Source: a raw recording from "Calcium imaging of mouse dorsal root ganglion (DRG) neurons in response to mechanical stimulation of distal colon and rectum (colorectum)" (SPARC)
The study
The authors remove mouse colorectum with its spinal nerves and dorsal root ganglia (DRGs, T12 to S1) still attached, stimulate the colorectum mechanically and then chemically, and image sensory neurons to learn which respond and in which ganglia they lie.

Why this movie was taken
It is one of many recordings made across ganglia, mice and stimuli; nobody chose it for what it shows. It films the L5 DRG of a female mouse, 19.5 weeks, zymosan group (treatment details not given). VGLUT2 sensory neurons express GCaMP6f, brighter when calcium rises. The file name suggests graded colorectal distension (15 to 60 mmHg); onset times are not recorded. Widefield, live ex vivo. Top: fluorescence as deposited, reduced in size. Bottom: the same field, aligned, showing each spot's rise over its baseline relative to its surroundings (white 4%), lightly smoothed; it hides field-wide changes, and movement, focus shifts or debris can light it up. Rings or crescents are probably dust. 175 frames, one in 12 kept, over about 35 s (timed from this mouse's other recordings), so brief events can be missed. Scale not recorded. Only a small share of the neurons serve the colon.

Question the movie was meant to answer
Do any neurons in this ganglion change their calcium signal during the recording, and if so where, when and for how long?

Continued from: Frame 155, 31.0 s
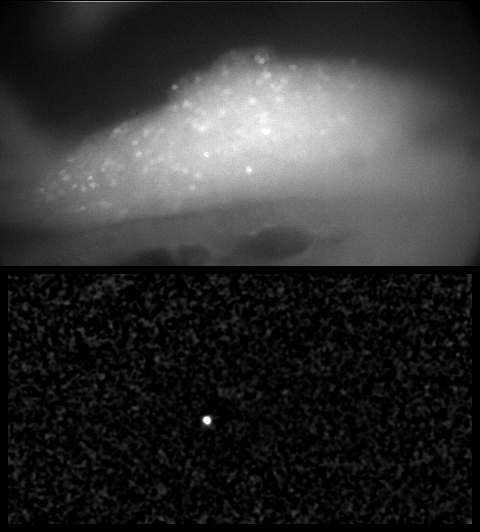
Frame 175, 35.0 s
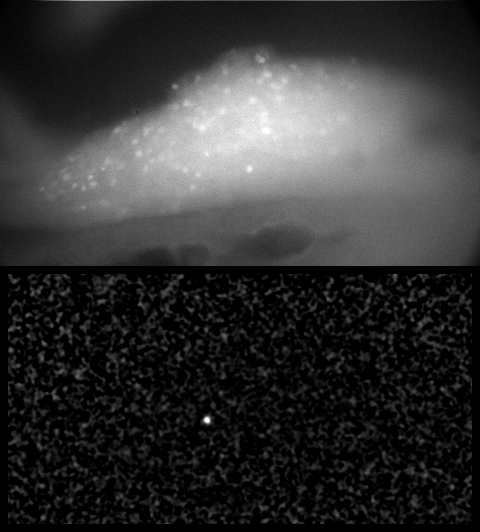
The mid-ganglion neuron sustains its calcium load for more than three further seconds, and the second neuron joins it for a third bout. The second neuron, toward the tapering end and lower margin, rises from about 31.0 s, reaches some 2 to 2.5% at 32.2 s and fades by about 34 s. Three seconds of raised signal suggests a weak spike train rather than a few spikes, so the mid-ganglion cell's drive is not wholly private. The two cells have now been active together in all three bouts, the mid-ganglion cell leading in the first and third.

The mid-ganglion soma stays above the map's ceiling through 34.4 s, slackening slightly to about 8% above baseline, then drops to about 6% by 35.0 s. About five seconds of raised signal makes continued spiking far likelier than slow clearance after one burst. The late decline suggests slower firing, through adaptation or a weakening stimulus, but the recording ends before it is complete.

Overall, a handful of neurons fired in bouts lasting roughly one to eight seconds, while most somata stayed flat. Without stimulus times, distension and spontaneous firing remain unresolved.

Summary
The L5 ganglion houses sensory neuron somata. When spikes from a peripheral ending, or generated locally, invade a soma, voltage-gated channels admit calcium and GCaMP6f brightens; pumps and exchangers then clear it. Here six neurons probably did this while most somata stayed flat.

The mid-ganglion neuron was already rising at 0.0 s, dipped at 3.0 s, crested near 4 to 5 s, fell steeply after 6.6 s, rebounded by 9.3 s and was quiet by 13.5 s. After two brief, small rises at about 23.5 and 25.7 s, it fired strongly from 29.6 s and was still raised at 35.0 s. The second neuron, near the lower margin, was active from about 0.4 to 5.6 s, 7.6 to 14.3 s and, weakly, 31 to 34 s. A blurred third signal joined the first two bouts, from 2.0 and 9.3 s. A fourth neuron fired briefly at 8.0 to 9.3 s. Two tapering-end neurons gave overlapping bouts, at about 17.7 to 19.9 s and 17.9 to 23.1 s. Plateaus of several seconds imply repeated spiking.

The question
Yes, some neurons change their calcium signal, and for the strongest cells the movie shows clearly where and for how long. The mid-ganglion and second neurons stand out together at 9.5 s, and the mid-ganglion neuron again at 31.0 s. The tapering-end neurons are convincing by their growth and decay. The fourth is weak here, but the same soma fires in three other recordings of this ganglion. The third signal is less certain because it is blurred, and the mid-ganglion neuron's two small rises are tentative because the tissue shifted. The first onset and last offset fall outside the recording. Whether distension caused any bout is not answered, because stimulus times are missing. Related work found only seven L5 colorectal afferents in 14 mice (PMC6513768), so six distension-driven cells in one view would be surprising, though these groups may differ.

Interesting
1. The mid-ganglion and second neurons are active together in all three bouts, yet lead and outlast each other differently: the mid-ganglion cell outlasts the second in the first and third, the second outlasts it in the middle one. Partly shared drive with different adaptation or receptive fields could explain this; fixed thresholds reading one pressure fit poorly, and chance overlap of spontaneous bursts remains possible. I am moderately sure. Repeated pressure steps with a logged trace and local probing of the colon would separate these.

2. The fourth neuron fires in this recording and in three others of the same ganglion, two with shear flow and two with distension, and the upper-margin tapering-end neuron also fires in one shear recording. These two could be spontaneously active, perhaps sensitised, or respond to both stimuli. The mid-ganglion neuron is silent in the other three, so it may be more stimulus-specific or simply burst rarely. Imaging without any stimulus, then cutting or silencing the peripheral nerve, would test this.

3. The most active neuron is dim at rest, while many bright somata never respond. Bright cells may have more indicator, higher resting calcium or injury, or simply no stimulated ending. The contrast is clear, its cause a guess. Stimulating the nerve electrically and then applying potassium would show which bright cells can respond.

